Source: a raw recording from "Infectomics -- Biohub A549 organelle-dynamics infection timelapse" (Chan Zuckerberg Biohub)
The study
The archive filmed live A549 human lung adenocarcinoma cells on Mantis, a combined label-free and light-sheet fluorescence microscope, under three conditions: uninfected (well B2), dengue virus at MOI 5 (B3) and Zika virus at MOI 5 (B4), 81 fields each.

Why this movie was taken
It is one dengue field (B3) of a systematic collection, not chosen for what it shows, and may be uneventful. Left: fluorescence, green = CAAX-mScarlet (plasma membrane), magenta = H2B-IFP (nucleus). Right: label-free phase of the same field, one plane. No channel reports which cells are infected. There are 11 frames, 120 min apart, from 5 to 25 h after infection, taking the archive's 'hours post perturbation' as the first frame; 0.260 µm per pixel. Fluorescence is a projection that may not span the whole cell depth, reduced in size and shown at gamma 0.7 with fixed contrast; the brightest parts can saturate. Bleaching, drift and focus are uncorrected. Events shorter than 2 h can be missed. Fields of one well can overlap, so they are not independent replicates.

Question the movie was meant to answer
What, if anything, changes in the shape, membrane, nuclei and phase texture of cells in a dengue-infected well over this period, and how does it compare with uninfected and Zika wells?

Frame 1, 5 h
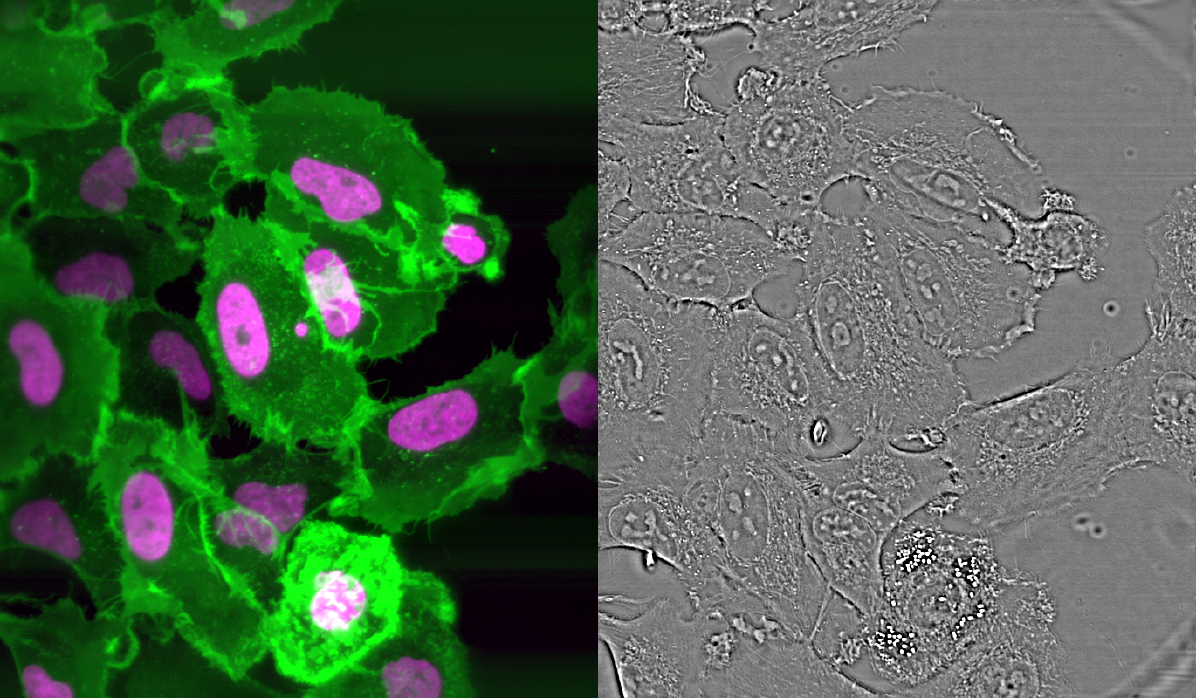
These A549 cells are lung adenocarcinoma epithelial cells, which spread on the substrate, adhere loosely to neighbours and keep dividing. Lipid-anchored CAAX-mScarlet marks their plasma membrane and some internal vesicles, and H2B-IFP marks chromatin. In other work, dengue enters by endocytosis and copies its RNA on remodelled ER in the cytoplasm, with progeny usually released from about half a day onward. The experiment asks whether that load alters cell shape, membrane, nuclei or texture; no marker identifies the infected cells.

At 5 h most cells look like healthy interphase cells: they lie flat, with smooth oval nuclei, nucleoli distinct in phase, and fine spikes (filopodia or retraction fibres) along their margins. They form a patchy sheet with open edges and some overlap, and none is clearly in mitosis. Uneven reporter levels probably reflect differing expression.

Two cells stand out. One low in the sheet has intense, mottled CAAX signal and clusters of highly refractile granules, perhaps lipid droplets or lysosomes. Another, at the free edge, is small and contracted, with a compact nucleus and membrane blebs, so it may be dying or poorly attached. A small H2B body near one nucleus is probably a micronucleus, common in cancer lines. This early, none of these can be attributed to dengue.

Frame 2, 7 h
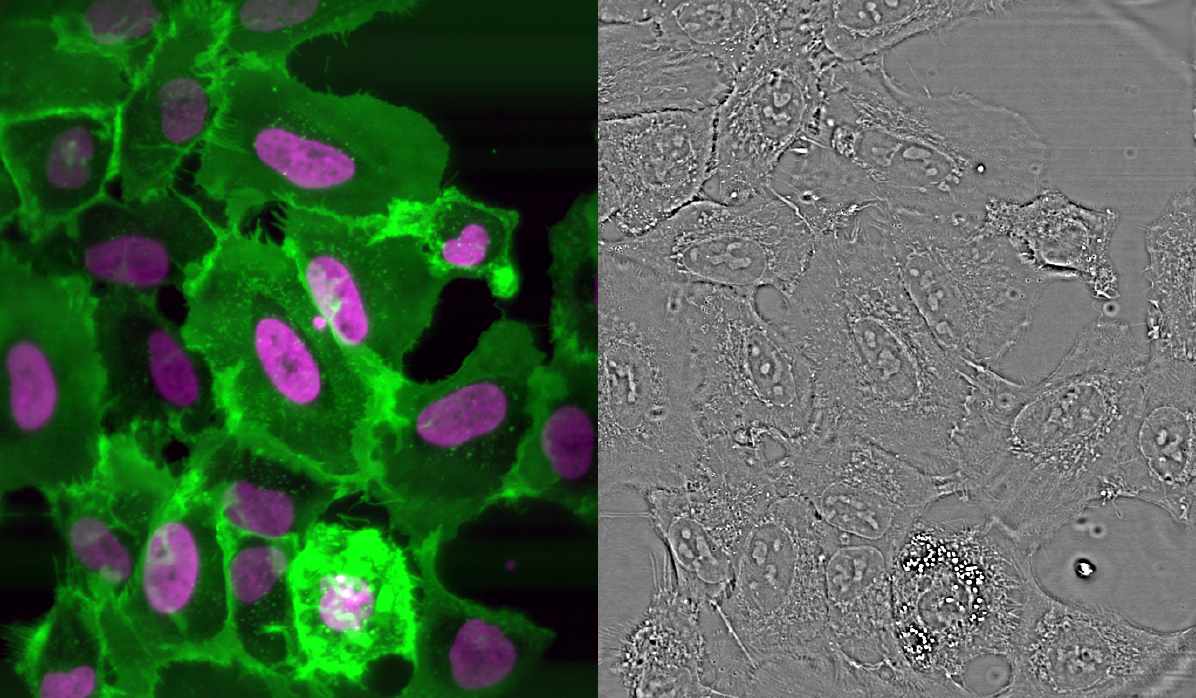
The sheet is spreading and rearranging, as migratory A549 cells do, with no sign of general damage. The two central cells and their neighbour to the right have broadened and narrowed the gaps between them. The large cell at the upper free edge has replaced much of its spiky margin with a smooth, thin lamella, which suggests actin-driven protrusion. Nuclei stay oval with clear nucleoli, though the central one has turned as its cell reshaped, and none is in mitosis.

The small edge cell has lost most of its blebs and re-extended angular protrusions. Its nucleus is now indented but not fragmented, so my suggestion that it was dying is weakened; it was perhaps respreading after rounding. The CAAX-rich cell remains attached, with prominent granules now ringing its nucleus, perhaps stored lipid or lysosomes. The small H2B body persists, now close to the right-hand nucleus, although cell overlap leaves its owner uncertain. Dengue may be replicating, but nothing here identifies it.

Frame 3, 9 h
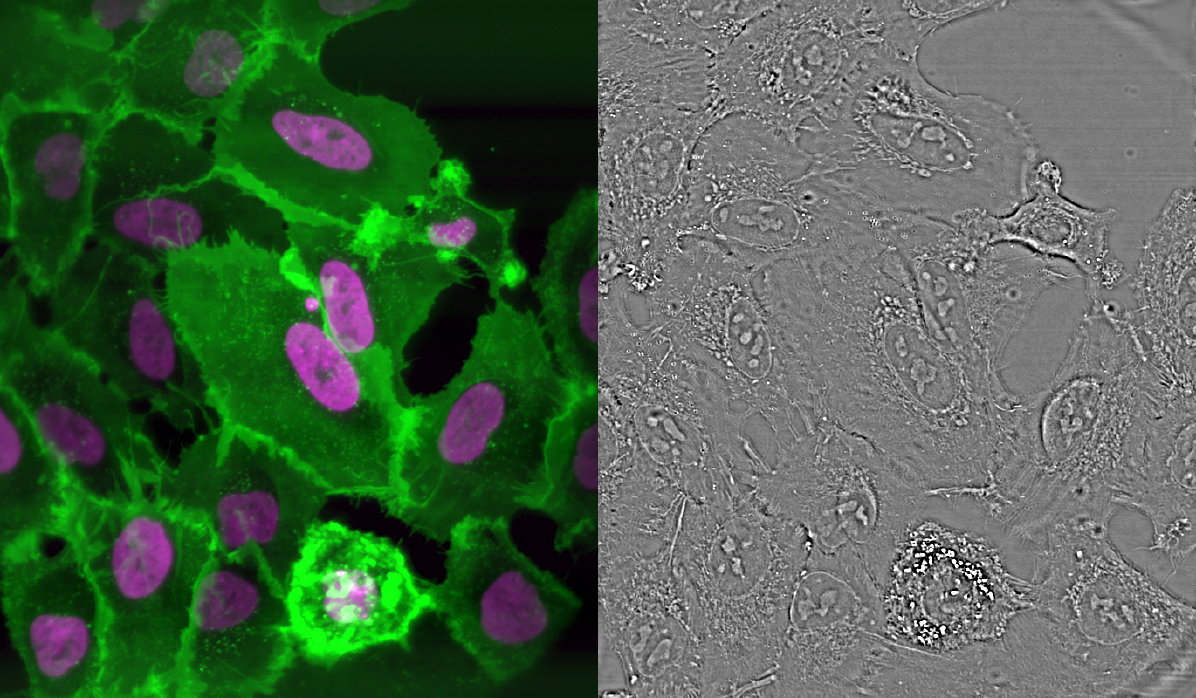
The sheet is still moving rather than failing: cells are migrating past one another, closing some gaps and opening others. The central cell is becoming polarised. Its lamella has spread away from the right-hand neighbour and carries scattered CAAX puncta, probably vesicles, while its nucleus lies off-centre against that neighbour's, a bright membrane boundary between them. Cells have filled the open area at the lower left, but a gap has widened above the CAAX-rich cell, which is now rounder, with refractile granules across most of its cytoplasm; stress is possible.

One nucleus beside that cell has become notched, more likely squeezed by neighbours or its cytoskeleton than fragmenting. No cell is in mitosis.

The small edge cell is stretched on thin processes and carries a new granular bleb, so its recovery is less secure than I suggested. The putative micronucleus lies on the central cell's side of the boundary, favouring that cell as owner, though overlap remains possible. None of this is specific to dengue.

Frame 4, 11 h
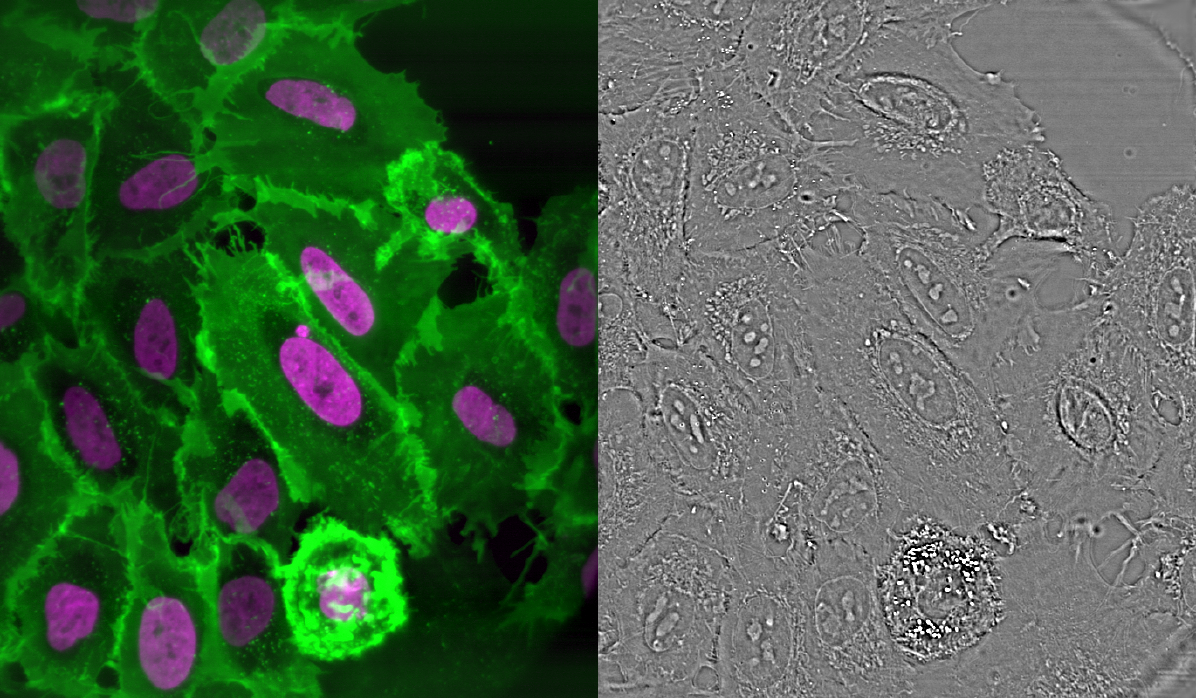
The sheet keeps remodelling by migration, with no cell in mitosis and no spread of damage. The central cell has narrowed into a long, polarised shape parallel to its right-hand neighbour; their nuclei have slid apart, and its lower end has advanced into the gap above the CAAX-rich cell, probably by actin-driven protrusion. The small H2B body now abuts the tip of the central nucleus, inside that cell's boundary, which strengthens the case that it is this cell's micronucleus or a nuclear bud.

The notched nucleus has become ovoid, supporting reversible squeezing, while the right-hand cell's nucleus is now smaller in outline and indented, perhaps deformed in turn. The cell right of the CAAX-rich cell has left its place, probably by migrating, and fine fibres beside the new gap look like retraction fibres.

The small edge cell has lost its bleb and respread with a ruffled margin, so recovery again looks likelier. The CAAX-rich cell is rounder and still granule-packed but intact. Nothing here identifies dengue.

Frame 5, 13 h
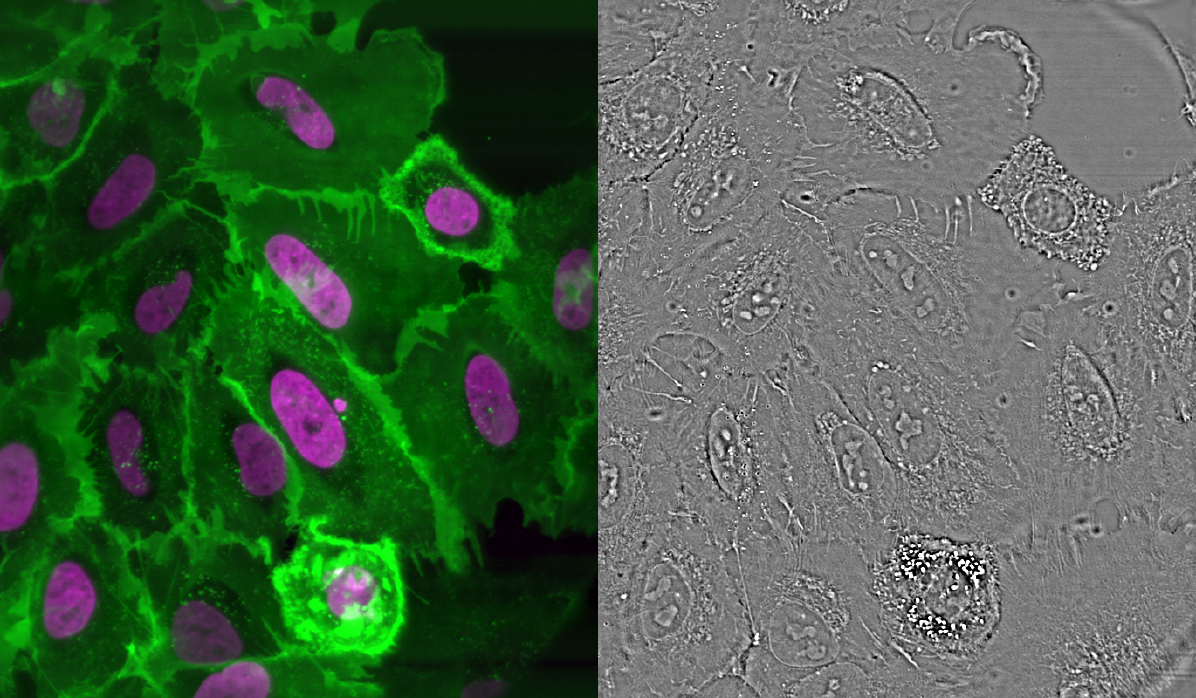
The cells are still migrating and reshaping, with none in mitosis, and the deformations continue to look reversible. The right-hand cell's nucleus is again a long, smooth oval, and the gaps near the CAAX-rich cell have narrowed as neighbours spread into them. At the upper free edge, the large cell has pushed out a broader lamella with a thick, textured rim in phase, probably actin-driven ruffling.

The small H2B body has moved from the central nucleus's tip to its side, with a thin gap between them. This favours a separate micronucleus over a bud.

Several nuclei left of centre are now bent or indented, two with CAAX puncta clustered beside the concavity. Vesicles gathered near the centrosome, or cytoskeletal forces, could explain this; dengue-remodelled membranes are possible but not shown.

The small edge cell is now compact and angular with a rounder, intact nucleus, though its margin is granular. The CAAX-rich cell has become more angular, and rounded bodies appear to overlie or dent its nucleus. It remains attached.

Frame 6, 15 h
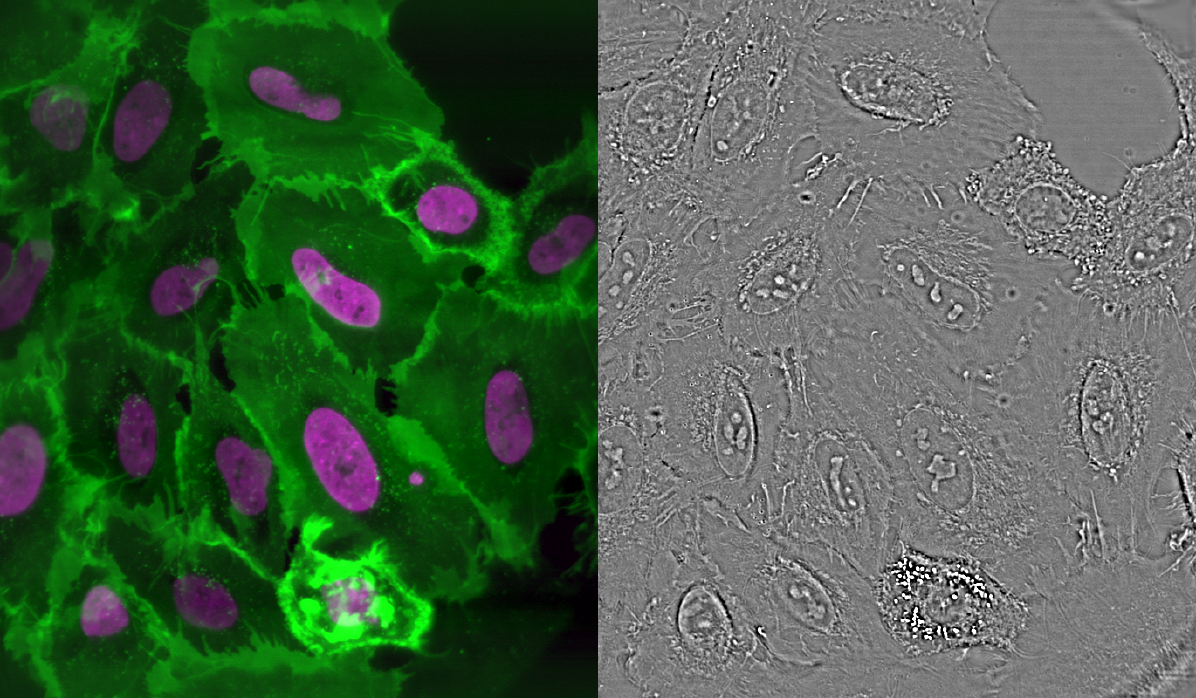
The sheet remains intact and motile, with no cell in mitosis. The small edge cell has now met its right-hand neighbour, which moved up to it. Its nucleus is intact, so it is behaving as a viable cell, although both cells have granular margins in phase. The large cell at the upper free edge has lost its thick ruffled rim and withdrawn to a straighter, spiky margin, suggesting a protrusion-retraction cycle.

The central cell has spread its lower end beside the CAAX-rich cell. The small H2B body now lies well away from the nucleus within that cell, strongly supporting a micronucleus.

Nuclear shape still changes both ways: one formerly indented nucleus left of centre is smoothly oval, while those of the upper-edge cell and the cell above centre are more bent. Shifting cytoskeletal forces probably explain this. The CAAX-rich cell is extending angular processes, but large CAAX-rich bodies, possibly swollen vesicles or membrane folds, crowd its irregular nucleus. Stress remains plausible; infection is unproven.

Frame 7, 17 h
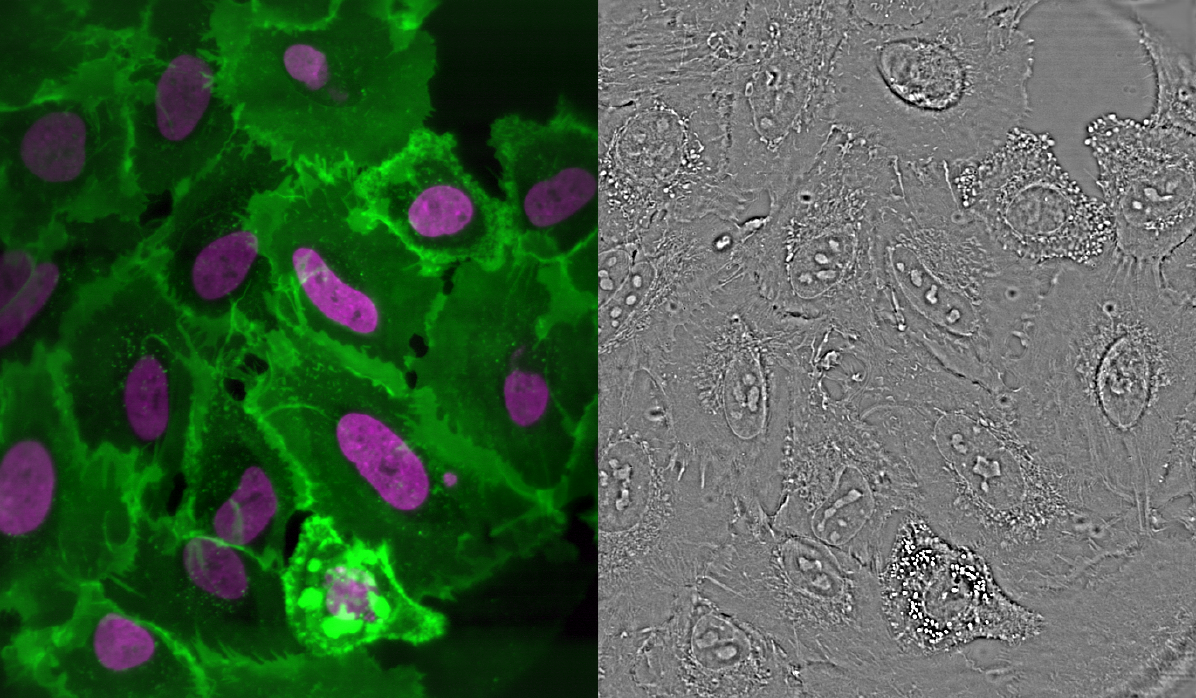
The sheet remains motile and attached, with no mitosis or visible cell loss. Two neighbours left of the CAAX-rich cell have slid together until their nuclei almost touch across a bright boundary. CAAX-rich bands cross both nuclei, probably membrane folds or overlapping cell edges; the upper nucleus is indented there, consistent with mechanical deformation.

The central nucleus has turned and moved toward its micronucleus, which remains separate. The upper-edge and right-hand nuclei look shrunken in H2B, each with a dim extension, but phase shows larger ovals with intact outlines. Part of each may lie outside the projected depth, so this is not good evidence of condensation, and some earlier apparent shrinkage may share that cause.

The small edge cell and its neighbour have partly separated, both still with conspicuous granular margins, so the contact was at least partly transient. The CAAX-rich cell has extended a tapered process, while its large CAAX-rich bodies look rounder, perhaps swollen vesicles. It can still protrude despite possible stress; infection remains unproven.

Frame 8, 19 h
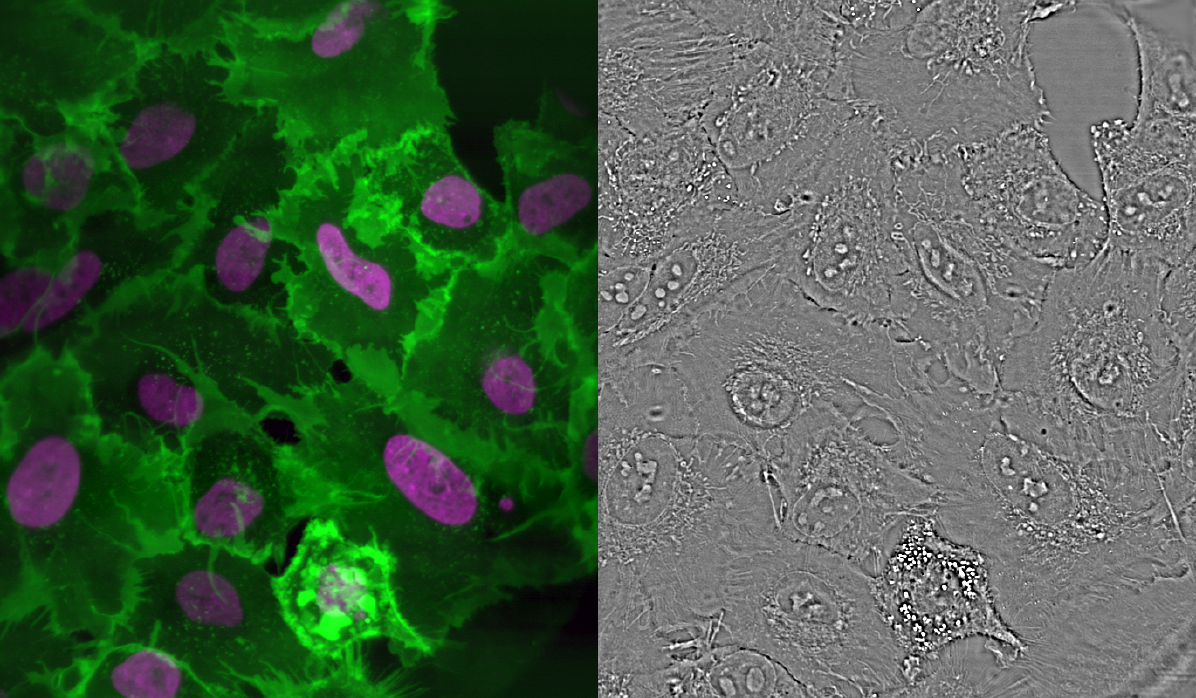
The cells are still spreading and migrating, with none in mitosis and no visible loss. The small edge cell has changed most: it has flattened and pushed a broad, ruffled lamella over or against the cell to its left, while its conspicuous granular margin has largely disappeared in phase. This probably reflects renewed actin-driven spreading, and argues against that margin being the start of irreversible injury.

The two nuclei left of the CAAX-rich cell have separated and become rounder, again favouring reversible deformation. CAAX bands still cross them, so the bands outlast close nuclear contact. Above them, a cell has spread toward the centre as its nucleus changed from a long to a rounder shape. The central nucleus and its micronucleus have shifted together, still separate. The right-hand nucleus is fuller in H2B, supporting a depth effect at 17 h.

The CAAX-rich cell keeps its granules and large bodies, but its tapered process has shortened. It remains attached; infection is unproven.

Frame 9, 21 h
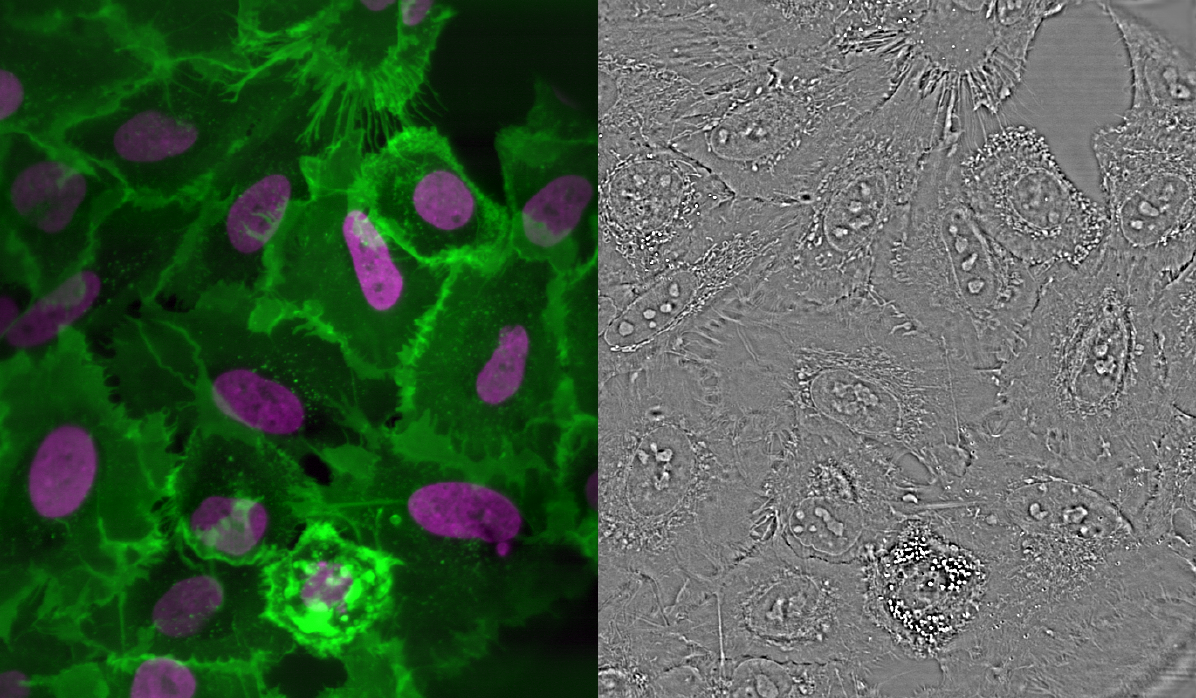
Two cells at the upper free edge have contracted in opposite directions. The large one has drawn its body up and away, leaving a fan of long CAAX-positive retraction fibres, probably membrane tethers held by old adhesions. Two H2B outlines at the field border could be lobes of its nucleus or separate nuclei. The small edge cell has withdrawn its lamella and rounded, with its granular margin back in phase. That margin now looks like a recurring feature of contraction, though stress remains possible.

Below, the cell above the CAAX-rich cell's left neighbours has carried its nucleus toward the centre, leaving folds and small scalloped gaps behind. The previously bent nucleus beside the small edge cell has straightened, supporting reversible deformation. The micronucleus now touches its main nucleus again; fusion is not shown.

The CAAX-rich cell has lost its tapered process and become more compact, keeping its granules and bodies, so stress looks likelier. Migration could explain most of this; nothing identifies dengue.

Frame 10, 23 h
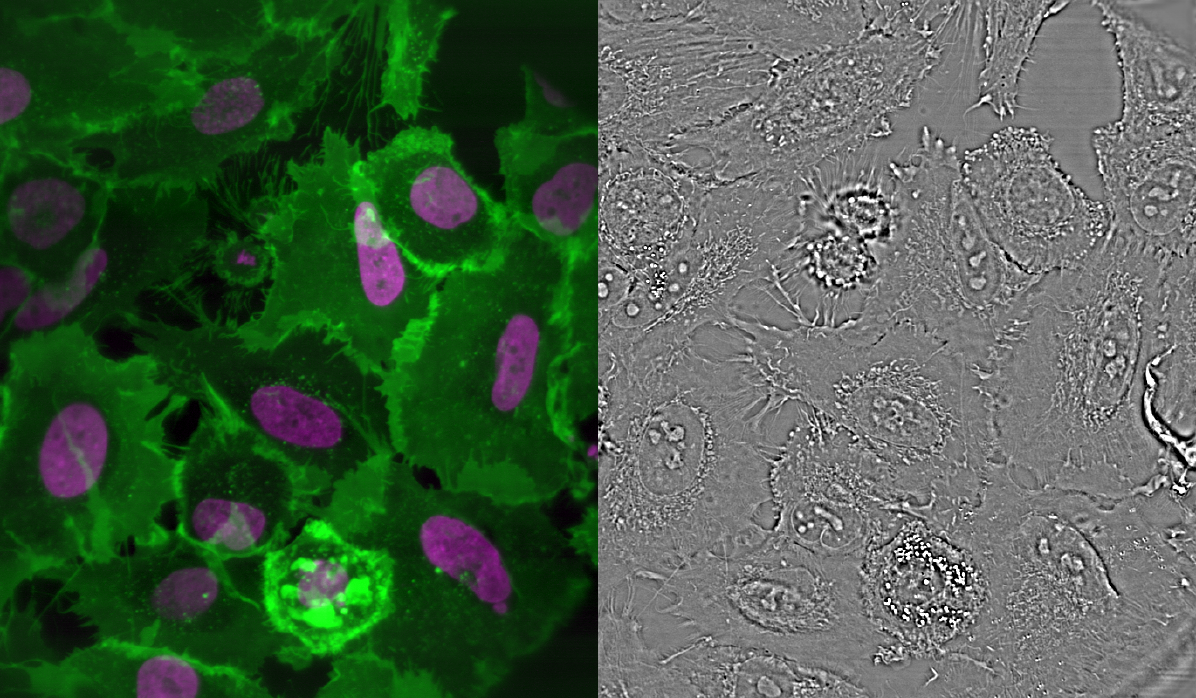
Cells are now entering and completing mitosis. The cell left of the small edge cell lay flat with an oval nucleus at 21 h; phase now shows two rounded, touching bodies of similar size, tethered by radiating retraction fibres, with gaps opened around them. One contains a jagged, compact H2B mass about 6 by 4 µm inside a CAAX ring, and the other shows two faint H2B specks. This fits telophase or cytokinesis, with most of the second daughter's chromatin probably above the projected depth. Both bodies have rough margins, so apoptotic shrinkage and blebbing remain possible; respreading of two cells would settle it.

The upper-edge cell has withdrawn further, leaving long tethers, while its left neighbour has carried its nucleus about 20 µm toward the vacated space. That nucleus has turned coarsely granular in H2B and its nucleoli and rim have faded in phase, as expected of chromatin condensing in prophase.

At the right border a cell has rounded, with a thick refractile margin and small compact H2B bodies; it may be dividing or dying. The micronucleus remains a small knob against its nucleus's tapered end. The CAAX-rich cell remains compact, granular and attached. None of these events can be attributed to dengue.

